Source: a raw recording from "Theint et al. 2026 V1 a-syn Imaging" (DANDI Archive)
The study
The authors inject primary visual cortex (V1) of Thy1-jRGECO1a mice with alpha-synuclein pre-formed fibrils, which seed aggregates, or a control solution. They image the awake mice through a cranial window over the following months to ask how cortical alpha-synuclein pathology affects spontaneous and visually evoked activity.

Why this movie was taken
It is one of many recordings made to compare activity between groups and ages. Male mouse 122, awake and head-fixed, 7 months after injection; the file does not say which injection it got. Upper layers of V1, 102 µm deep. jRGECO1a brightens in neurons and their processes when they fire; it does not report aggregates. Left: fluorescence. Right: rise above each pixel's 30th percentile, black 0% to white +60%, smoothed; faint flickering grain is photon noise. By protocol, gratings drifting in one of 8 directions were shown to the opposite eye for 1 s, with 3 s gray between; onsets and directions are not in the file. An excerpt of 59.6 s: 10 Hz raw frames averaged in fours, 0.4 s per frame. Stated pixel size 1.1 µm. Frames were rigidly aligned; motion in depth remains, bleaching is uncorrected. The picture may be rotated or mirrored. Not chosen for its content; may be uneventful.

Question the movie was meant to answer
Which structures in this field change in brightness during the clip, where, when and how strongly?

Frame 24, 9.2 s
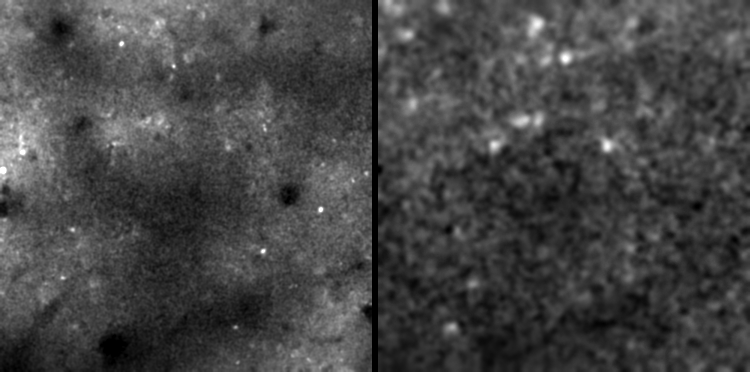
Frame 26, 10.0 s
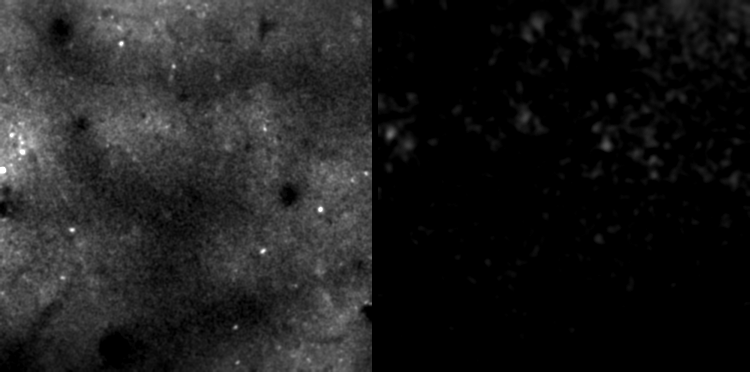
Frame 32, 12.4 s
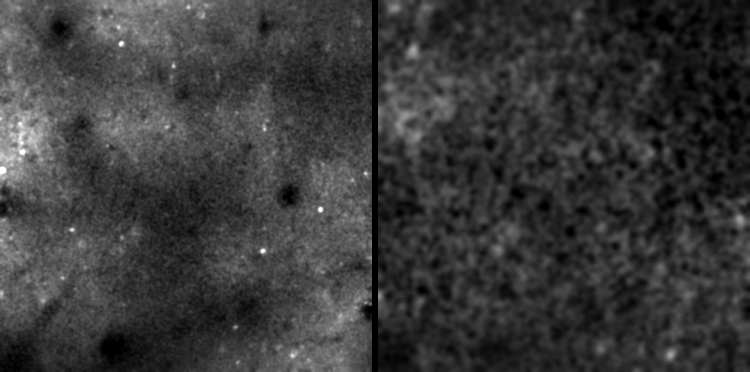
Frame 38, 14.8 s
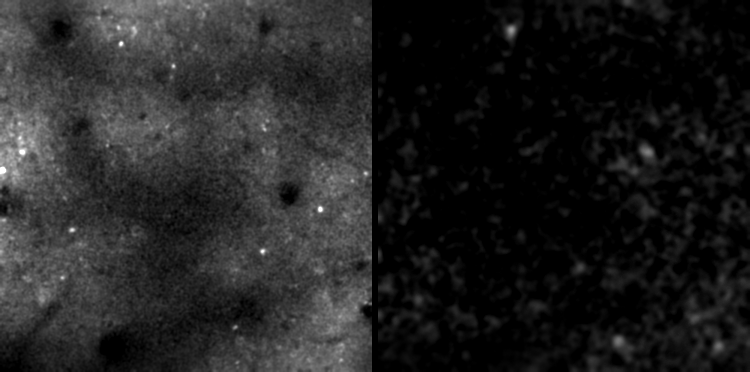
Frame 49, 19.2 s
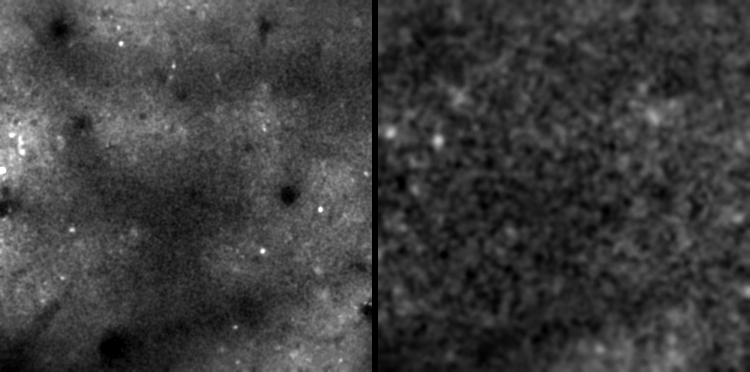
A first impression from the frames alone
Its four responses form two pairs, each 8 grating cycles (32 s) apart, as a repeating sequence of 8 directions would produce. Seen: the notes and sheets place its clear responses at 9.2, 21.2-21.6, 41.6 and 53.2 s, in step with the mid-field structure. These are cycles 3, 6, 11 and 14 of 15, so 3 pairs with 11 and 6 with 14. Background: 8 directions were shown, one per 4 s cycle. Inference: a fixed 8-direction order repeated about every 32 s would re-present the same two preferred directions in each block, so the responses that look unreliable may be precise tuning. The two preferred positions are 3 steps apart, so opposite directions would need a non-sequential order. Of the 1365 ways to place 4 responses in 15 cycles, only 21 give two such pairs, but the pattern was found after the fact in one structure.

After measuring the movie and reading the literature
Some visual responses recur every eight stimuli
A small structure in mouse visual cortex that seems to answer moving stripes unreliably gives its four large flashes in two pairs 32 seconds apart, and two of five other recordings clearly show the same 32-second repeat, so the eight stripe directions were probably shown in a repeating order, although this recording alone does not prove it.

Two tests would settle this and cannot be run: comparison with the stimulus log, and scoring the rest of the recording. Under two blocks of eight are present, so each pair is seen once.

Neurons in visual cortex often prefer one or two directions of drifting stripes. If the order is unknown, a precise cell looks unreliable. The first reader proposed this for one small structure.

The observation holds. Four large responses, of 28-39%, fall in cycles 3, 6, 11 and 14, two pairs eight cycles apart. Response strength is correlated at eight cycles (r=0.88; p=0.01, or 0.039 corrected for searching lags). Two weaker responses were overlooked and have no partner, so four of six events pair. The combinatorial argument is weak: half of all placements make two pairs at some lag.

The rest of this field gives limited support. With the target removed, activity patterns recur at eight cycles above chance in 12 of 12 overlapping selections, borderline after correction for phase and lag (p=0.05). But only 3 of 7 cycle pairs carry it, lag 7 is about as strong, neither half of the field is significant alone, and only 1 of 8 multiply responding structures pairs. Reshuffled blocks are therefore not excluded here. Tests at another phase found nothing.

Two of five other movies are clear. In mouse 285 the pattern peaks at exactly 32.0 s (corrected p=0.0145), 6 of 7 pairs carry it, and 10 of 20 structures pair against 3 by chance. In mouse 122 at five months 7 of 7 pairs carry it (corrected p=0.0185). In both, opposite halves of the field agree and lags 7 and 9 are low, unlike reshuffled blocks. Mice 123 and 284 show nothing; a planted repeat in 20 of 100 structures would have been found there, one in 5 often not. The 92 um plane is only suggestive.

Averaging four frames and the dF/F display cannot create a 32 s repeat: I used the fluorescence panel, divided by local surround, and frames are not duplicated. Excerpting limits the number of pairs.

Seen: recurrence at eight cycles in the target's large responses and in two other movies. Inferred: that a repeating direction order and tuning cause it. I keep about 88% for a repeating order in those two movies and 68% for the target. The nearest paper opened, PMC9981605, already studies predictable grating order in V1. The source paper could not be opened and may state the order. The biology is ordinary; the use is practical, for logless recordings.

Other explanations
1. Coincidence in one unreliable structure. For: found after the fact; 2 of 6 events unpaired; weak support from the rest of the main field. Against: lag-corrected p=0.039 and the prior reason for lag 8. About 20% for the target.
2. Directions reshuffled within each block of 8. For: common practice; in the main movie lag 7 is as strong as lag 8, so this is not excluded there. A simulated two-direction cell gives the target's pattern in 1.9% of runs. Against, in the 2 positive movies: 6 of 7 and 7 of 7 lag-8 pairs are high with lags 7 and 9 low, whereas reshuffling makes 5 or more of 7 same-direction in 0.13% of runs (noise in the pair threshold makes this less extreme). About 10% for the main movie.
3. Movement, focus or arousal recurring at 32 s. For: global brightness correlates at 32 s (main 0.45; 92 um plane 0.54); in mouse 285 the focus metric has lag-80 r=0.43. Against: surround-divided traces; main focus r=0.04; different structures respond in different cycles in mouse 285. About 4%.
4. Duplicated or spliced frames. Against: residual frame correlation at 32 s at most 0.18 (main) and 0.14 (mouse 285). Under 1%.

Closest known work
Nearest: PMC9981605 (opened at passages): mouse V1 two-photon with random or predictably rotating gratings. Same: V1 orientation-tuned responses to gratings in a predictable order. Differs: known stimulus times, deliberate design, no fixed 8-step loop. Left as new: only that an order repeating every 8 can be read from logless recordings of this dataset.
PMC7092962 (opened at passages): selectivity of mouse V1 neurons by depth. Same: selective superficial responses. Differs: 16 directions, long stimuli, known conditions.
PMC8643497 (opened for stimulus words): two-photon cortical imaging after alpha-synuclein seeding. Differs: passages returned concern whisking and stationary activity, no gratings.
PMC10849505 (not opened, abstract only): learned sequences in mouse V1 layer 2/3. Differs: multi-day learning and omissions.

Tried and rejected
- Main movie at an automatically chosen phase: no lag-8 excess (p 0.13-0.31), and none of the main structures paired in a check. That phase (4-7) was not the known response phase (2-4), except that a check's largest selection used 4.
- Counting paired structures in the main movie at the correct phase: 1 of 8, chance 1.3.
- 21 of 1365 alone: weak, since 689 of 1365 fit some lag.
- Whole-field brightness: mixed, other lags as high in several movies.
- Power: a repeating order imposed on 20 of 100 structures at 5 SD is found in 67-100% of runs, but on 5-10 structures in only 13-78%. So absence in mice 123 and 284 argues against many strongly tuned structures repeating there, not against a repeated order with few.
- Responses near 73 and 85 s: outside the excerpt, not testable.

